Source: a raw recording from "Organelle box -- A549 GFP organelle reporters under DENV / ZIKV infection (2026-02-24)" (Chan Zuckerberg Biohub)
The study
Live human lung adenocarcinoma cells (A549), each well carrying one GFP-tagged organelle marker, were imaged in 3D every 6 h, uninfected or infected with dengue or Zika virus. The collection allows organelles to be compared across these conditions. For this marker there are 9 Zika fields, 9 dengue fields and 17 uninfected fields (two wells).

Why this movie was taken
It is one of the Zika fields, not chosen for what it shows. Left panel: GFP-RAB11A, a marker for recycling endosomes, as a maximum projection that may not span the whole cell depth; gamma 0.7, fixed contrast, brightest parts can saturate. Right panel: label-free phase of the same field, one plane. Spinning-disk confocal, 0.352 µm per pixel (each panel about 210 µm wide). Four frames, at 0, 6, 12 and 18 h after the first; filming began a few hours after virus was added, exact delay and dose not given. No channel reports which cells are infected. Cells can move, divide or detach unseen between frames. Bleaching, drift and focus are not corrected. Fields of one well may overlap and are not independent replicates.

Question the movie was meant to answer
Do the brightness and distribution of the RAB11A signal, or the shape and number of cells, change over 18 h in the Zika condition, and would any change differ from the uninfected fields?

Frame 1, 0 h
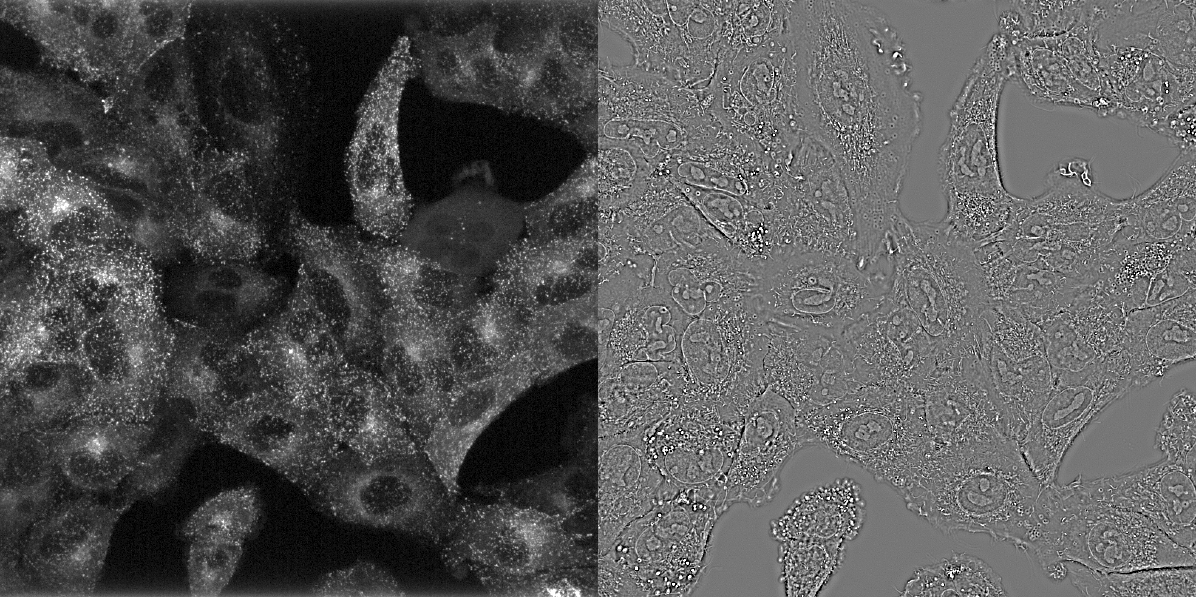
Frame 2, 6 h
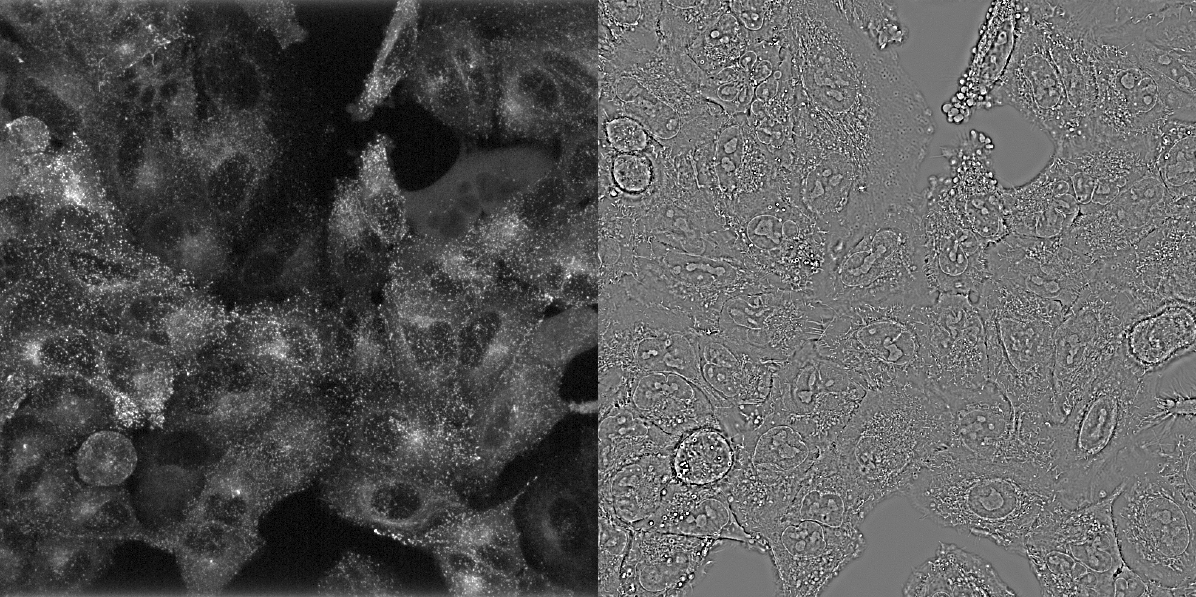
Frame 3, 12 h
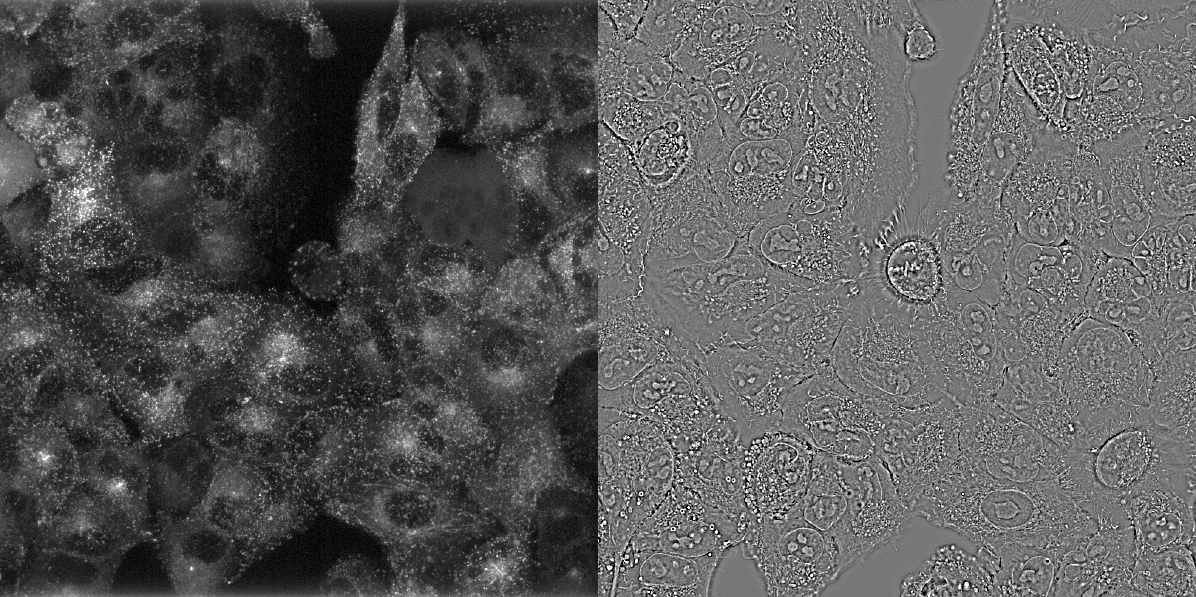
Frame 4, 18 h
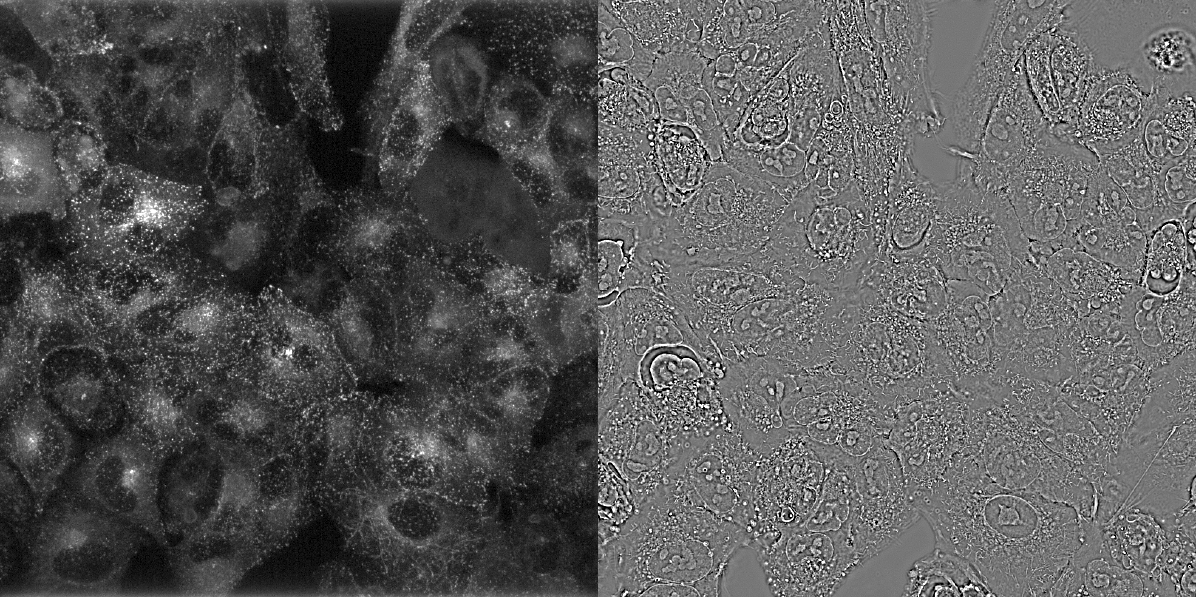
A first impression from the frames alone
A RAB11A-poor ring surrounds a centre that has its own compact RAB11A spot. Seen: at 18 h a dark GFP annulus, roughly 30 µm across on the contact sheet, surrounds a core with puncta and one small bright spot. A thin GFP rim bounds it outside. In phase the same place shows a smooth dome with nucleolus-like bodies and a clear crescent. No such ring is evident there at 12 h, so it formed or moved in within 6 h. Inference, three readings: (a) a cell inside a cell, where the inner cell keeps its own pericentrosomal recycling compartment and the ring is the surrounding vacuole; (b) a toroidal nucleus with centrosome and recycling endosomes in its hole, which the notes did not consider; (c) a large vacuole pressing on a nucleus. In reading (a), the central spot would suggest an inner cell that is still organised rather than being degraded. One projection cannot separate these.

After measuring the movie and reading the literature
Dark ring is nucleus, clear pocket and cytoplasm
In one cell of a Zika-treated culture, a dark ring around a bright recycling-endosome centre is real but is pieced together from the nucleus, a new clear pocket beside it, and endosome-poor cytoplasm, and the bright centre sits beside the nucleus rather than in a hole through it.

What could not be tested comes first: no z-stack, DNA, membrane, centrosome or viral label was available, so the cause of this ring and the infection of this cell are unknown. The account rests on one cell.

RAB11A recycling endosomes normally gather beside the nucleus, near the centrosome (established knowledge). The first reader saw a dark RAB11A ring around a centre with its own spot at 18 h, and proposed a cell inside a cell, a doughnut-shaped nucleus or a vacuole.

The ring is real: about 29 x 33 µm, most sectors 32-43 grey levels against 68 in the core, spot unsaturated. But phase shows it is not one structure. Above is a solid kidney-shaped nucleus capped by a smooth clear crescent. To the right is granular cytoplasm poor in RAB11A; below, a low-signal gap. The core lies beside the nucleus, not in a hole through it, which makes a toroidal nucleus very unlikely. Projection may have joined layers at different heights into this one ring.

At 6 and 12 h the likely same cell already had a focus beside its nucleus and a partial ring (7 and 6 of 12 sectors, then 10). What was new at 18 h was the clear pocket and a closed surround. I favour an ordinary recycling compartment that persisted while the cell compacted and a pocket opened (60%). One measurement pulls the other way: RAB11A in granular cytoplasm around the core fell from 0.76 to 0.60 of the core between 12 and 18 h, so some real exclusion may have occurred, although neighbours contaminate that zone.

That leaves room for a rival the first reader did not list. Zika gathers ER into a toroid with the centrosome in its core and a bean-shaped nucleus, and in A549 cells replication vesicles cluster at the centrosome. I found no report of RAB11A in that core, but the upper ring here is nucleus and pocket. Engulfment is less likely because the pocket is one-sided and no second nucleus was found inside the structure; partial engulfment stays open.

Clear crescents, as distinct from the ring, appeared late: none among detected bands at 0 and 6 h, one or two at 12 h, and at 18 h in 3 of 3 Zika fields, 1 of 1 dengue and 0 of 2 uninfected. Sorting was partly blind at 18 h and unblinded earlier, the detector is unspecific, and there is one well per virus: a lead, not a virus effect. The GFP ring itself does not separate conditions. The archive's 3D phase and virtual membrane and nuclear channels, with viral and ER labels in a repeat, would decide.

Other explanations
1. Cell within a cell, complete or partial (about 15%). For: double phase contour, GFP rim on the outer contour, round cells with crescents elsewhere. Against: clear space on one side only; one nucleus seen in the structure; no crescent-shaped host nucleus identified. A neighbour nucleus lies just above the dome, so partial overlap or engulfment stays open.
2. Toroidal flavivirus replication compartment around the centrosome, excluding RAB11A (about 20%, as main cause of the non-nuclear part of the ring). Not listed by the first reader. For: published geometry and timing; kidney-shaped nucleus; granular-zone RAB11A fell relative to core at 18 h. Against: the upper ring is nucleus plus clear pocket; nucleus already non-round at 12 h; infection unknown; ring detector does not separate conditions.
3. Toroidal nucleus (under 3%). Against: phase nucleus is a solid kidney with nucleoli, and the spot is outside it.
4. Focus, saturation or display artefact alone (under 3%). Against: independent phase change in the same cell; unsaturated spot; stable panel brightness. Projection can merge heights: it could have joined unrelated layers into one ring and is part of the favoured account, not excluded.

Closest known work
PMC8699624 (opened, passages) is nearest to the ring: in Zika-infected SNB19 cells the ER forms a toroidal viroplasm beside the nucleus, centrosome in its core, nucleus bean-shaped; toroid in 60% of infected cells at 24 h. Same: ring, core, dented nucleus, approximate timing. Differs: ER/viral labels, other line, no RAB11A in passages read, no clear crescent.
PMC13517270 (opened, passages): centrosome in the core; only the MR766 strain consistently formed a discrete toroid. Differs: no RAB11A in passages read; strain here unknown.
PMC13288479 (opened, passages): Zika and West Nile replication vesicles cluster at the MTOC on one side of the nucleus in A549 cells, vimentin-caged. Same line; no RAB11A ring in passages read.
PMC7508361 (opened, passages): Zika paraptosis-like vacuolization in myoblasts; cites Monel 2017 (not opened). Differs: cell type, 48 h.
PMC10907354 (opened, passages): entosis review; crescent host nucleus, large vacuole around inner cell. Differs: one-sided space here.
Left as new: only a possible RAB11A position inside the toroid core, which this movie cannot show.

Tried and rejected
A strict phase-contour detector found the target but missed other visible crescents, so its zeros do not count. A looser dark-band detector gave 9, 12, 17 hits in Zika fields, 5 in dengue and 4, 2 in uninfected at 18 h, but many were edges, round cells or debris; at its stricter setting it gave no separation (3, 2, 2; 1; 1, 1), so only hand-sorted crescents are used. GFP ring counts not used as evidence of infection: uninfected reached 4 at 12 h and dengue 4 at 0 h. Toroidal nucleus rejected from the phase overlay.

